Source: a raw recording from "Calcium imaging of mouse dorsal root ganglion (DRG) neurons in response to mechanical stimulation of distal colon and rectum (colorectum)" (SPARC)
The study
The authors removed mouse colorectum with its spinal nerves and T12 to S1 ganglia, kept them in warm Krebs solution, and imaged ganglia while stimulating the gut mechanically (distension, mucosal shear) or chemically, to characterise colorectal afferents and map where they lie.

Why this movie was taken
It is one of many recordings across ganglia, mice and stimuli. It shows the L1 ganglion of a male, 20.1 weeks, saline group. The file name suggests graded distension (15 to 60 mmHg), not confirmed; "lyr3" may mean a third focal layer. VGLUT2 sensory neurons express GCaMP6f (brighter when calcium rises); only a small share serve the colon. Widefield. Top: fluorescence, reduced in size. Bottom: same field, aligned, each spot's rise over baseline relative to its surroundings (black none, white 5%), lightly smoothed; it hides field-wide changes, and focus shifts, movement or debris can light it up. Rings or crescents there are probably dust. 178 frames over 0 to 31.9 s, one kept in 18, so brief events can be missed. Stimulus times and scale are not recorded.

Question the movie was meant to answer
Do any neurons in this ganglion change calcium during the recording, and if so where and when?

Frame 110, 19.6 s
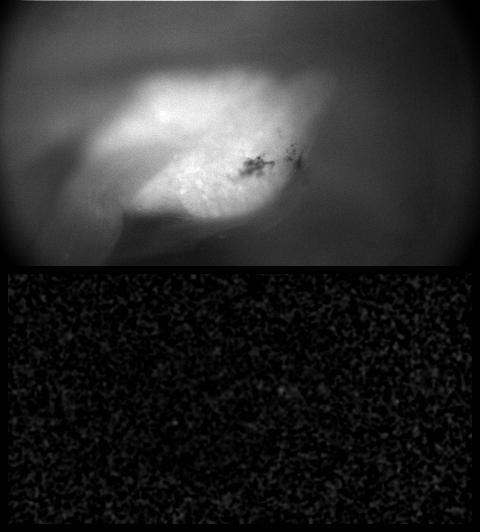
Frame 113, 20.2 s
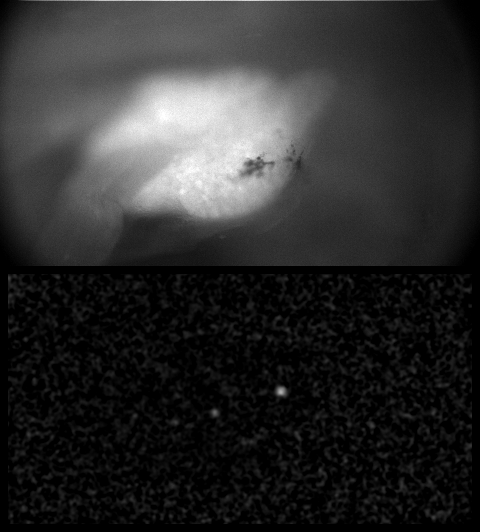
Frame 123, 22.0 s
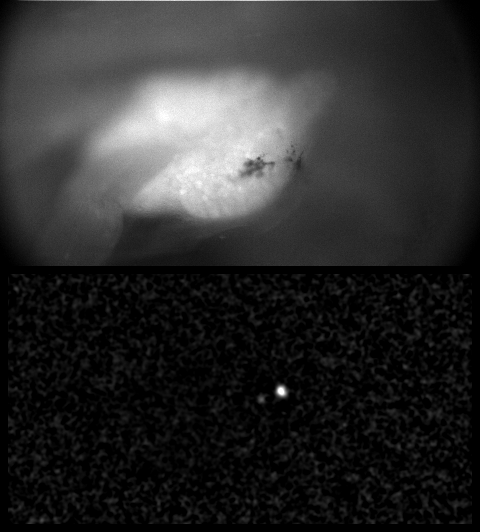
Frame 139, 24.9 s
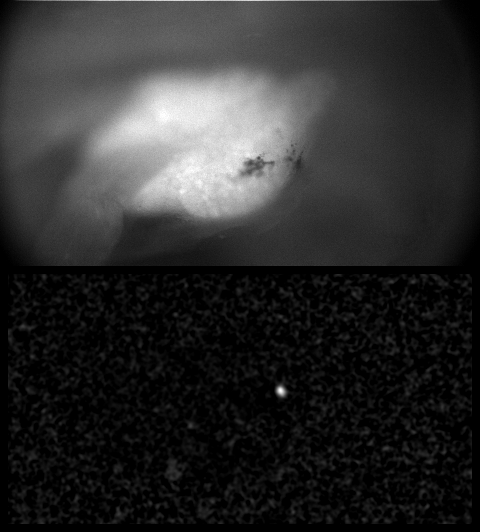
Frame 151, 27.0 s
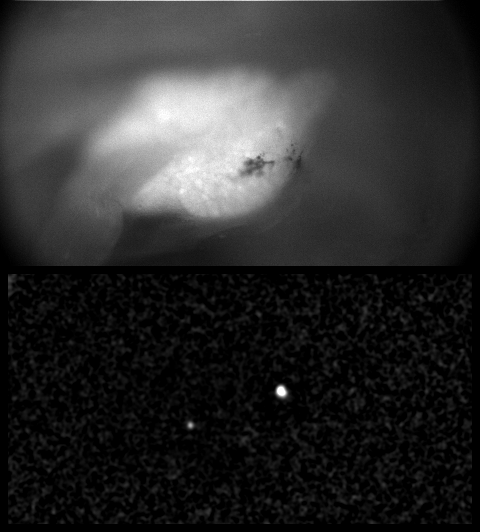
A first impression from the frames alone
One soma loads calcium for over four seconds, partly clears it, then loads again. Seen: the neuron is near baseline at 19.5 s. It climbs stepwise to about 13% at 23.6 s (raw values from the notes), falls to about 4% near 25.5 s, reaches about 11% at 27.0 s and has largely cleared by 31 s. Most of the first climb occurs while the ganglion is still, and neighbouring somata do not follow, so focus or movement is a poor explanation. Known: closely spaced spikes sum their GCaMP6f transients. Inference: an accelerating spike train, or calcium entry or release that outlasts the spikes. Ramping up over four seconds differs from the fast peak and adaptation expected of a phasic mechanoreceptor. Slow adaptation, intrinsic bursting and a growing gut contraction are all open.

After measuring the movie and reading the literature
A nerve cell fires in irregular bursts
One mouse sensory neuron brightens twice over several seconds late in a gut-distension recording; what is probably the same cell makes similar staircases in 2 of 5 other recordings, so ordinary summed spikes in irregular bursts are the likeliest, though untested, explanation.

No pressure, voltage or nerve-block record exists, so the cause is inferred; what follows concerns one cell in one mouse.

The two-phase signal is real. A soma above the pigment flecks rises from about 0.5% at 18-18.9 s to 14% at 23.6 s, falls to 3.7% at 25.6 s, reaches 11.5% at 27.0 s and declines to about 4% by 31 s. The first 4-5% coincides with a slide of the ganglion and cannot be separated from it. The main climb occurs in nearly still tissue: 8.75%, when none of 25,703 other pixels gained more than 1.5%. Within that window it does correlate with residual shift (-0.59) and pigment contrast (-0.45), but the same or stronger defocus at 4-7.5 s left the cell dark.

In 2 of 5 other movies, both in layer 1, an active cell lies within 0.7 pixel of the predicted place, a match expected by chance less than 0.3% of the time per movie. There it gives four isolated events of 3-4%, each decaying over about a second, and staircases of 10-12% over 2-3 s during shear. In the third usable movie, at nearly the same focus, it is silent; two layer-2 movies are out of focus for it. The simplest reading is that the present climbs are similar staircases, blurred. The decay, 0.7-1.4 s, does not call for calcium release that outlasts spikes, but that was not tested. Fitting summed transients does not decide it, since the time-reversed trace fits nearly as well. If spikes sum, the input roughly trebles during the first climb, so the first reader's accelerating train remains a fair inference.

Whether distension is the trigger is less clear. Shared tissue movements in three distension movies fit 5 s steps every 8.4 s (p=0.001, surviving removal of any one movie), as the Methods describe. The first climb begins with the inferred third step, which favours a high-threshold afferent. Against this, the second begins in the gap and subsides in the fourth step, and the layer-1 cell is most active before the first step. Neither movie shows significantly more input during steps than gaps (p=0.20 and 0.87), though four steps give little power. I put ongoing irregular bursts at about 55%, evoked firing with after-discharge at 25%, and gut contractions at 20%.

Paired electrode and optical recording from the same group already shows single transients up to 4 Hz and merging at higher rates; spontaneous ganglion transients are also published. Only this cell's time course is new. The top panel carries the effect, so display smoothing did not make it, but keeping one frame in 18 hides individual spikes.

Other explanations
Distension-evoked afferent with a noxious threshold and after-discharge (about 25%): for, the first climb begins with the third inferred step and input per step is 1.0, 1.6, 9.4, 5.4%/s. Against, gap input after it is 8.3%/s, the fourth step is weaker than the third, and in lyr1_1 the 0-2.7 s pre-step period is the highest of all (16.2%/s).
Gut contraction driving the bursts (about 20%): compatible with all traces; no gut record to test it.
These two and ongoing firing (55%) divide the question of trigger.
Calcium entry/release outlasting spikes (about 10%): not tested and not excluded; not needed given the decay and the staircases of unit-like events.
Focus or movement producing the whole signal (about 3%): see observation; it may contribute to the first 4-5%.
Two overlapping cells (about 5%): centroid and width constant, but this plane is blurred.
Different cells in layer 1 and layer 3 (about 10%): position alone identifies the cell; depth is not resolved. If so, the case for ongoing bursts in this cell falls to its small events at 0-3 and 14.6-16.5 s.

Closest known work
Nearest: PMC6513768 (opened, passages and Results): same group, method and 100 fps, focal planes 50 microns apart; simultaneous sharp-electrode recording shows transients follow single spikes up to 4 Hz and merge at 8 Hz. Differs: L5-S1, evoked responses; word search for spontaneous, ongoing, ramp or adapting found nothing.
PMC7991386 (opened, most of text): same preparation including L1, and summation; differs as above.
PMC11017743 (opened, passages): spontaneous transients in mouse DRG neurons in vivo, 91.9% blocked by lidocaine; differs in GCaMP6s, L4, inflamed paw.
PMC12140901 (abstract only): clustered firing after nerve injury; not matched here.
Left as new: only this individual cell's time course, one example.

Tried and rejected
Focus/motion as the whole cause. Overlapping somata. Clustered firing: best correlation elsewhere in the main movie is 0.67 at the ganglion edge (y 217), probably tissue movement but not proved; at most 0.28-0.33 in layer 1. Sum-of-transients fit as evidence: dropped, because the time-reversed trace fits nearly as well. Image-difference step detection: too noisy. Layer-2 flatness as silence: not accepted. Positive control: the same measure shows a 6% change in a neighbouring cell in lyr3_2, where this cell is flat. 
Data handling: the ratio is from the top panel, so the bottom panel's smoothing and clipping did not produce it. Keeping 1 frame in 18 (0.18 s) cannot create multi-second climbs repeated over dozens of frames, but it can hide single spikes and rise times, and apparent unit events may be doublets. Ring subtraction and size reduction dilute amplitudes. Two-dimensional widefield projection could mix out-of-plane cells: half-width is about 3.7 px here against about 2.5 px in layer 1, so the cell is out of focus here. The lyr1_1 baseline is uncertain (trace dips to -4% at 25 s).

